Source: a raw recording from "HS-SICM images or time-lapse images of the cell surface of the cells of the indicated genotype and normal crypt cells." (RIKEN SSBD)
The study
The authors use high-speed scanning ion conductance microscopy (HS-SICM) to map the surface of living organoid-derived cells from normal mouse intestinal crypts, from mouse intestinal tumours with different combinations of driver mutations, and from human colon cancer lines with or without TGF-β.

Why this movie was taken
It is the one recording of the AKT genotype (ApcΔ716 KrasG12D Tgfbr2-/-), in a set with one recording per condition, apparently for comparing genotypes and normal crypt cells. No stimulus is recorded. A glass nanopipette measures height point by point, without contact or labels. The single panel is a top-down view, probably of the apical surface; colour is relative height, dark brown low through gold to white high (usual convention, no colour bar). There are 25 frames, listed as 23.4 s apart (0 to 562 s), with no printed clock. Lateral and height scales are unknown; the field is probably a membrane patch some micrometres wide. Each image is probably interpolated from 50 x 50 points. Frames appear levelled, so overall rise or fall is not shown, and are not aligned, so a whole-pattern shift may be drift. Straight vertical streaks or steps and single-point specks are probably scan artefacts.
Question the movie was meant to answer (inferred): what relief does the surface of live AKT cells have, and does it change over minutes, and if so how?

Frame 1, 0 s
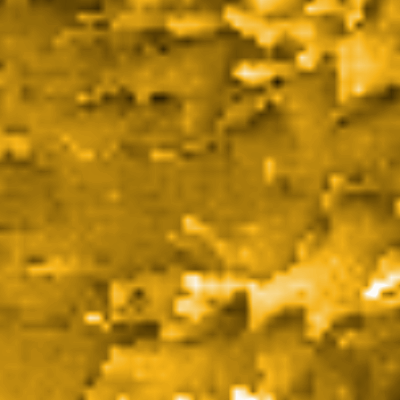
The system is the living surface of an AKT intestinal tumour cell: plasma membrane anchored to a thin actin-myosin cortex. In other epithelia, bundled actin supports microvilli and branched Arp2/3 networks push up folds and ruffles, while myosin tension and membrane-cortex linkers hold the rest flat, so relief reflects how the cortex is organised. Known work suggests how the mutations could bear on this: Apc loss keeps Wnt/β-catenin signalling on and removes a cytoskeletal regulator, KrasG12D can drive Rac-dependent ruffling through PI3K, and Tgfbr2 loss cuts off TGF-β signalling. The recording tests whether this relief persists or remodels over minutes, with no stimulus given.

At the start, the surface is uneven in its organisation. Much of it is a low, nearly smooth plain, while raised membrane is concentrated toward one side, in two groups. In the close-up, one broad elevation tapers into a ridge and sends out blunt lobes separated by hollows, with a taller, narrow crest nearby. This looks more like folds or ruffles than an even carpet of microvilli, though the coarse sampling could miss or merge individual microvilli. The elevations could also be overlapping cell margins. One frame cannot show whether they are growing, retracting or stable.

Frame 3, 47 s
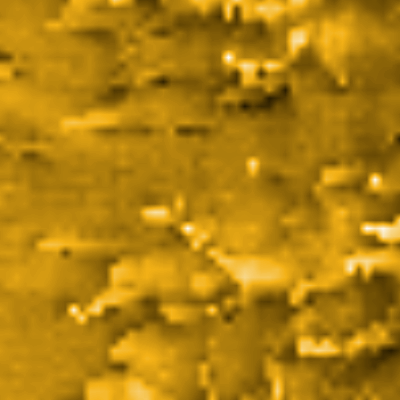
The raised membrane remodels within tens of seconds while the plain stays nearly smooth, so the cell is rebuilding its relief locally. The broad elevation first narrows and loses height by 23 s, though its lobes persist. By 47 s its tapered ridge has lost its far end, leaving a compact plateau and a separate toothed ridge. Beneath it, a new ridge rises from a low area by 23 s and is still there at 47 s, so it is unlikely to be scan noise. In the second group, a block-like elevation sinks to a lower wedge. Beside it, separate raised pieces give way by 23 s to a continuous curved rim with a trough behind it, which reads as a row of beads by 47 s.

Many features shift the same way, by about 2% of the field width per frame, probably drift, but the tall crest moves further and neighbours change shape, which drift alone cannot explain. This pace suits ruffles, where actin assembly probably lifts new folds as older ones lose support and are pulled flat by cortical tension. Sliding cell margins remain possible, but this rise and collapse favours folds. Without an actin label or inhibitor, the KrasG12D-Rac link stays a guess.

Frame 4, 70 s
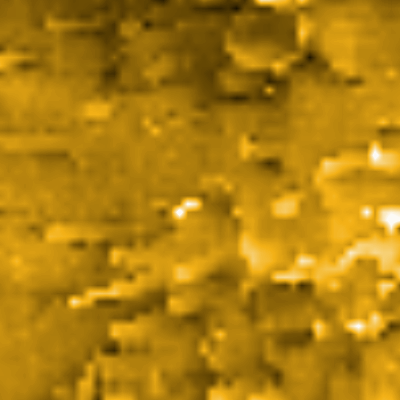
The cell redistributes its raised membrane rather than simply gaining or losing it. The compact plateau shrinks to a narrow wedge, with small separate pieces beside it, while the neighbouring toothed ridge loses its teeth and becomes a broader, continuous, arched fold. Membrane above that fold also stands higher against its surroundings, and a small new block appears nearby. The ridge that rose by 23 s has already largely broken into isolated peaks, so some folds last under a minute. The plain and a thin ridge bordering it persist, with a modest shared shift that is probably drift.

Neighbouring folds growing and shrinking together suggest local control of the cortex, probably actin assembly in one place and loss of support or tension in another. In the second group, the curved rim first seen at 23 s is a continuous line again, lower than before, and still partly encloses a hollow. It could be a cup-like ruffle: in Dictyostelium, stronger Ras activity makes such cups larger (PMC5154761). A coarse height map cannot show membrane uptake, and the cup has not closed.

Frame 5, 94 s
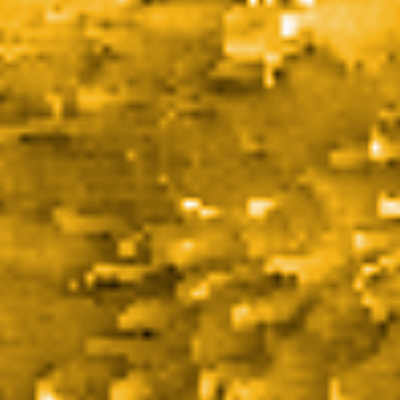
The cell keeps reshaping individual folds while its low plain survives. In the second group, the hollow inside the curved rim has filled to nearly rim height, leaving a raised block. The whole neighbouring margin also reads higher, so levelling may contribute, but the floor has gained height on the membrane on every visible side of it: it was level with the low ground outside the rim and now stands well above it, and it has closed most of the gap to the high membrane next to it. Actin may have pushed the floor up, or membrane may have closed over it; a height map sees only the upper surface, so uptake remains unproven.

The arched fold has split into a short ridge and a thin, curved rim around a new hollow, while the narrow wedge has flattened. Nearer the plain, the thin bordering ridge has separated from the raised membrane beside it as a trough opened between them, and small peaks have probably merged into a block. Many features shift together, but the small block from 70 s appears displaced the opposite way, or was replaced. Local cortical assembly and collapse fit this better than drift alone.

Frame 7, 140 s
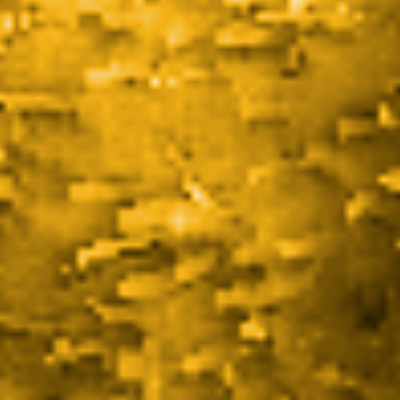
The cell loses some folds while keeping others, so lifetime varies across one surface. In the first group, the thin curved rim left by the arched fold collapses by 117 s, leaving a smooth, gently domed area; by 140 s that margin is low and almost featureless, with a shallow depression. Actin support probably failed there and cortical tension flattened the rim. The arched fold's remaining ridge also dwindles to a short crest. In the second group, the block that had filled the cup-like hollow has broken by 117 s into separate pieces around lower ground, with no sign of closure, and by 140 s it has mostly drifted out of the scanned area, so its fate is unknown.

Elsewhere the membrane builds. Two neighbouring peaks merge into an oblique crest, the membrane beneath becomes a broader plateau, and a narrow knob that appears by 117 s widens into a block. The thin bordering ridge and its trough survive, shifting with their neighbours.

The plain's centre stays fairly smooth, though low ridges and a block now roughen its outer part. It abruptly reads higher than the far margin. Bulk cell-shape change is possible, but levelling probably contributes, because the tall patch at the opposite edge has mostly drifted out of the field.

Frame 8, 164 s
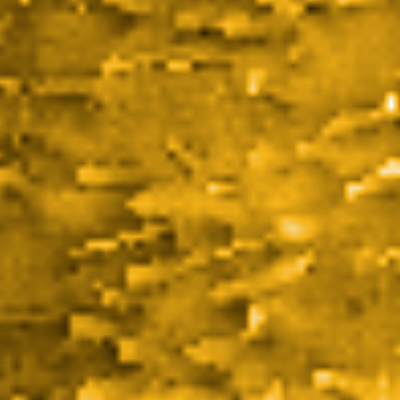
The cell gathers some raised membrane into ridges while other folds lose height. In the first group's margin, a broad, uneven band narrows into an oblique ridge, highest at one end, the rounded bump above it stands taller, and a squat block below becomes a narrow peak. Farther along, two separate peaks join into another oblique ridge. Sharper relief against nearby membrane suggests local construction, probably actin pushing along narrow lines. Meanwhile the oblique crest built by 140 s shrinks to a short remnant and the plateau beneath loses its peak, as if cortical tension is outpacing actin support there. The thin bordering ridge thins and breaks up, though its trough persists.

The far margin again reads higher than the smoother plain, so its 140 s drop was probably largely levelling, though the rim's loss still stands. Its depression is now a small, shallow pit. The shared shift is probably drift, but it cannot explain these opposite shape changes.

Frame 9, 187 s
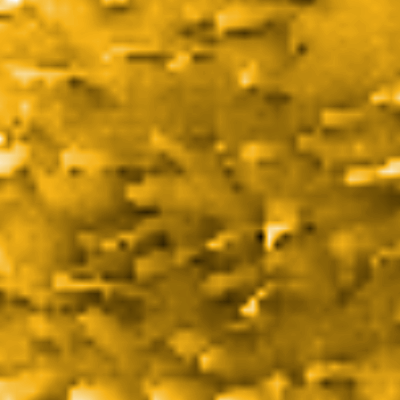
The cell keeps turning over its folds, and two of the oblique ridges seen at 164 s prove short-lived. In the first group, the long ridge has mostly flattened, leaving a low stub, and farther along the margin another has broken into separate blocks, while a third beside it stays joined. Actin support was probably lost along most of the failing ridges, letting cortical tension pull the membrane down. Nearby, the rounded bump has become a sharp, angular crest beside a small pit, while the narrow peak below gains a thin oblique tail. A new straight, thin ridge also appears near the plain, and the plain itself now carries roughly twice the fine relief it had at the start, so local construction has reached membrane that was quiet. The pit is only a few scan points across, too coarse to read as endocytosis.

The plain's side now reads higher than the far margin, reversing 164 s. Its block and ridge keep their arrangement, so levelling probably dominates, though bulk cell-shape change remains possible. Many features share a modest shift, probably drift, which cannot explain the fragmentation.

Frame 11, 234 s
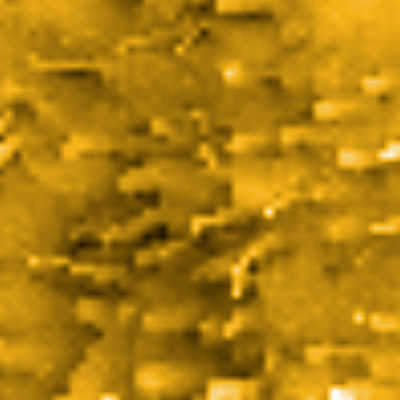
The cell swaps one kind of fold for another in the first group, broadening membrane in one place and drawing it into a thin line in the next. The sharp angular crest is gone by 211 s, and a broader plateau stands there, then softens by 234 s. Just below, the narrow peak first compacts, then lengthens within one frame interval into a curved ridge. This growth is much larger than the shared shift, so actin assembly probably spread along a narrow line while the crest lost its support.

The plateau's oblique lower edge now lines up with a thin ridge beyond it, above a trough. This edge persists in two frames, so it is probably real; its straight vertical side may be a scan step. The crest's pit has vanished and another lies beside the new ridge, which suggests a hollow next to a fold rather than endocytosis. The straight ridge from 187 s fades, then reads as a stepped line, so it has persisted or been rebuilt.

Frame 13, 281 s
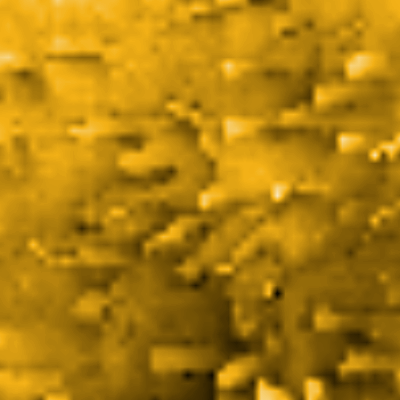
The cell dismantles the curved ridge soon after building it, while the plateau above survives. By 258 s the ridge has broken in two: its upper part is a short, thick wedge and its lower part an isolated upright piece. By 281 s the wedge has become a fainter oblique line beside a broad, low swelling, and only a stub remains lower down. Actin support was probably lost first mid-ridge, letting cortical tension flatten the membrane piecemeal.

The trough between plateau and ridge also breaks up and shallows, so membrane is redistributed rather than simply lowered. Farther along, low fragments give way to a thicker oblique ridge, so construction continues. The plateau, its edge peak and several blocks persist through a shared, probably drift-like shift, extending the mix of short- and longer-lived relief.

A pit again sits on the same side of a steep fold, so it may be partly a scanning error. The opposite margin's higher reading is probably mostly levelling.

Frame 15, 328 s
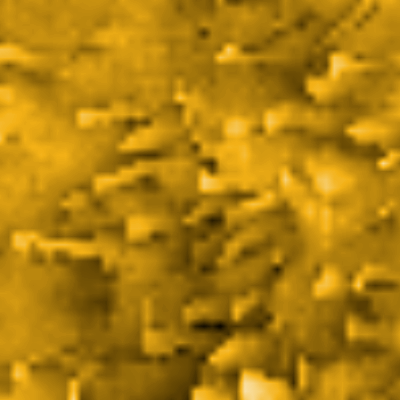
The cell extends the raised plateau sideways while rebuilding the ground where the curved ridge collapsed. By 304 s raised membrane reaches beyond the plateau's flank, and by 328 s a broad, high crest stands there, while the plateau's edge peak has lengthened into a short, sloping ridge. This is probably actin assembly spreading outward from a supported area; levelling may add to that side's general rise, and the crest's vertical streak may be a scan artefact. Below, the low swelling subsides and the faint oblique line breaks up at 304 s, then a short oblique crest stands there at 328 s, so this cortex can apparently be rebuilt within one frame interval.

Elsewhere, the thicker oblique ridge from 281 s compacts into a block, but a neighbouring oblique ridge forms as beads by 304 s and becomes continuous, so fold growth may begin at several points that later merge, though coarse sampling could also create beads. Near the margin, the stepped ridge seen at 234 s is still recognisable: it breaks into pieces at 304 s, then is joined and thicker by 328 s, so an established fold can be interrupted and restored in place.

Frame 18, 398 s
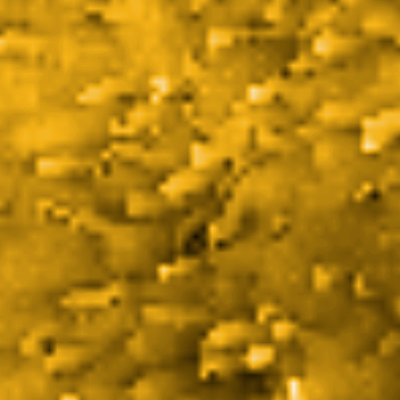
The cell opens a hollow between folds while the raised membrane extended by 328 s sinks back. A longer oblique ridge appears below the plateau by 351 s, then separates by 375 s into an upper curved fold and a short lower ridge. The low ground beside and between them is widest at 375 s, and by 398 s it has drawn in to a smaller core that is just as deep. It spans several scan points in successive frames, so it is more credible than the earlier pits, but it does not show uptake. Cortical tension probably pulls down membrane where actin support fails, while the flanking folds stay supported.

Beside the hollow, another oblique ridge thickens progressively from 328 to 398 s, slower than the sudden ridge at 351 s, so fold growth varies in pace. The broad crest shrinks by 351 s and is nearly smooth by 375 s, and the plateau's edge ridge flares at 351 s, then disappears, so that extension was transient. The long marginal ridge thins and breaks into beads, so beading can accompany disassembly and is not by itself evidence of growth from several points.

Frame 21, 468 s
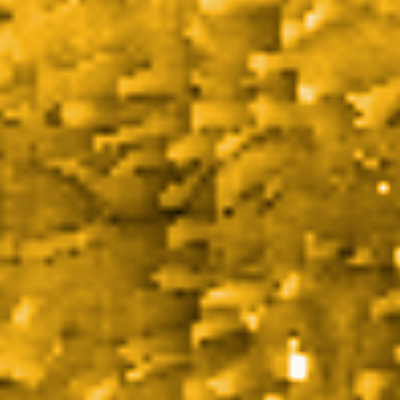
The cell rebuilds relief inside the hollow, so that low floor was still able to raise membrane. By 422 s, low pieces stand within it. Through 445 s they gather into an oblique fold, and by 468 s this is a distinct ridge between narrow troughs. Actin assembly has probably resumed locally against cortical tension. The thick oblique ridge above persists throughout, so neighbouring patches of cortex keep different lifetimes.

Beside the hollow, the beaded marginal line becomes a continuous thin ridge by 422 s, stays joined at 445 s, then shortens by 468 s as low membrane spreads along it. Its beading at 398 s therefore need not have meant disassembly; it may have been a reversible dip in support or coarse sampling. This line has stayed recognisable since 234 s, so some folds outlast the short ones by minutes. A nearby block broadens, then narrows to a low oblique strip by 468 s.

Most features share a drift-like shift, which cannot explain these changes. A very tall peak stands out at 468 s, about two scan points from a narrower peak that showed at the field's edge at 398 s, so it may be a recurring protrusion or a scan error.

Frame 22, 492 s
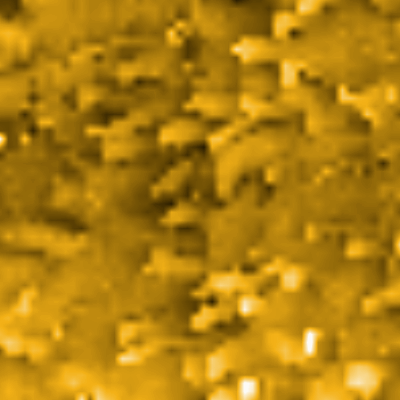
The cell merges two folds into one broader elevation beside the hollow, while membrane around them breaks into smaller relief. At 468 s, two oblique ridges lay apart with a trough between them; by 492 s much of that trough has filled, leaving a compact plateau with a thin tip. Actin assembly probably raised the floor between the ridges, though their membranes could also have slid together. Nearby, a broad raised sheet splits into low pieces, a block narrows to a wedge, and a long oblique edge gives way to low swellings, as expected if cortical support failed in patches. Levelling may exaggerate this side's overall drop.

The fold rebuilt inside the hollow persists as an oblique ridge, supporting real regrowth there. It shifts with its neighbours, probably by drift. The very tall peak from 468 s is gone from its exact drift-predicted place, but a narrower tall peak stands about two scan points away; brief, moving protrusions or scan errors both remain possible.

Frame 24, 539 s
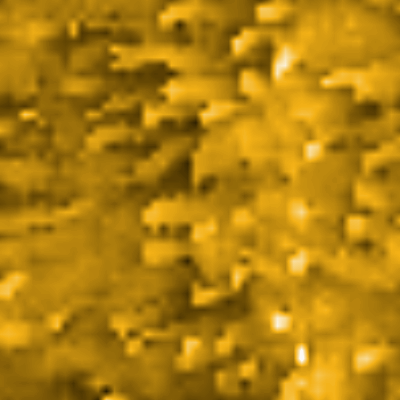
The cell broadens the merged elevation beside the hollow into a wide plateau. At 515 s its core is still a short oblique fold, but by 539 s raised membrane reaches well beyond it. Actin support has probably spread sideways through the cortex, although levelling may exaggerate the rise. The rebuilt ridge inside the hollow survives, lower and less distinct, leaving a deep pocket against the plateau. Next to it, a small wedge widens over both intervals into a thick fold, steadier growth than the plateau's sudden spread. Beyond them, pieces scattered at 492 s give way to longer folds, so this fragmented cortex could still raise membrane.

Farther from the hollow, the upper of two bright ridges subsides into an uneven sheet while the lower one persists, again showing unequal lifetimes. The margin beyond abruptly reads lower, probably mostly levelling. Some very tall peaks now recur about one scan point from where the shared drift would carry them, one from 492 to 515 s and another from 515 to 539 s. That favours short-lived protrusions over single-point errors, but the peaks also keep nearly the same place in the scan, so scan errors are not excluded.

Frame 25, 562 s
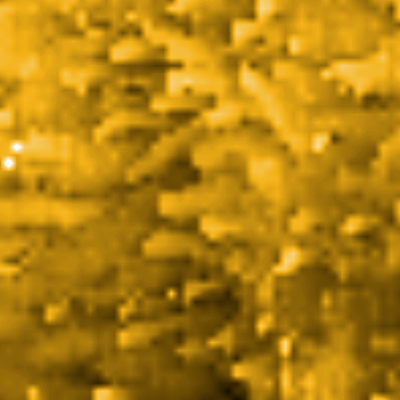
The cell carves its wide plateau into narrower folds, so the plateau's sudden spread by 539 s was short-lived. Beside the hollow, an arched fold and a separate block now stand with lower membrane between them. Farther out, a long oblique ridge appears within one interval where there had been a short block and an uneven sheet. Actin support has probably narrowed to lines while tension lowers the membrane between, though one frame cannot show that this ridge lasts.

The rebuilt ridge inside the hollow becomes longer and sharper, and the pocket beside it stays open, so its dip at 539 s was not collapse. The margin that dropped then reads high again while the opposite corner reads lower, which supports levelling. Two new point-like peaks are probably scan errors.

Over these nine minutes the AKT surface keeps remodelling without a recorded stimulus: folds last from under a minute to several. The steady shift adds up to nearly 60% of the field's height, so much of the membrane now in view was not scanned at the start, and only folds followed along the shift count as lasting. This recording alone cannot assign the remodelling to the genotype.

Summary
The surface of this AKT tumour cell is plasma membrane over a thin actin-myosin cortex. Actin assembly probably lifts folds, and cortical tension flattens them when support fails; the movie measures only height.

At 0 s raised membrane was grouped beside a large, smooth plain, which roughened over the first three minutes. By 23 s a new ridge had risen within one frame interval, and it had largely broken up by 70 s. A curved rim beside a hollow stood from 23 to 70 s in the second group. The hollow filled by 94 s and the resulting block broke up by 117 s, without visible closure, as it drifted out of view. From 164 to 281 s ridges formed and fragmented in the first group, while a plateau present from 211 s lasted longer. That plateau extended sideways by 328 s, and the extension was nearly smooth by 375 s. A hollow opened by 375 s, and a ridge rebuilt inside it between 422 and 468 s persisted to 562 s. Beside it, merged folds spread into a wide plateau by 539 s, which was an arched fold and separate block by 562 s.

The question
The movie answers the question partly. The surface carries irregular ridges, blocks, plateaus and hollows beside smoother membrane, rather than an evenly resolved carpet of microvilli (0, 140, 562 s). The relief changes over minutes: folds rise, merge, fragment and flatten, some in under a minute, while others, such as the thin marginal ridge (234–468 s), last several. After correction for the shared shift, similarity between frames falls from about 0.5 at 23 s apart to 0.27 at 70 s and 0.1 at three minutes, so most of the pattern is renewed within minutes, though scan noise adds to the loss. The clearest local evidence is 23–70 s, 211–281 s and 375–562 s, where neighbours change in opposite ways and shared drift cannot explain it. Heights, true widths and net rise or fall remain unknown. Coarse sampling may hide microvilli, and drift of nearly 60% of the field brings different membrane into view. One recording cannot attribute this behaviour to the genotype: the normal crypt recording loses its pattern about as fast, and the AK recording somewhat more slowly, with one recording of each.

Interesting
1. Neighbouring folds had unequal lifetimes: the curved ridge broke up between 234 and 281 s while the plateau above survived. Local differences in actin turnover or membrane-cortex linkers could explain this. I am fairly confident of the difference, not of its cause. Drift-corrected HS-SICM with labelled F-actin and ezrin, plus Arp2/3 or ezrin inhibition, would test it.

2. A ridge regrew inside the hollow (398–562 s). The cortex there may have kept an assembly site, or signalling may have restarted. I am moderately confident of regrowth; sliding membrane is an alternative. Rac and PI3K sensors would show whether activity precedes the ridge, and uptake of fluorescent dextran would test whether the hollow internalises membrane.

3. Raised areas twice spread sideways and then subsided or narrowed (304–375 s and 515–562 s). This could be excitable actin assembly followed by inhibition or contraction. Confidence is low, because levelling may exaggerate both spreads. Faster, unlevelled imaging with an actin label, with and without myosin inhibition, could test it.

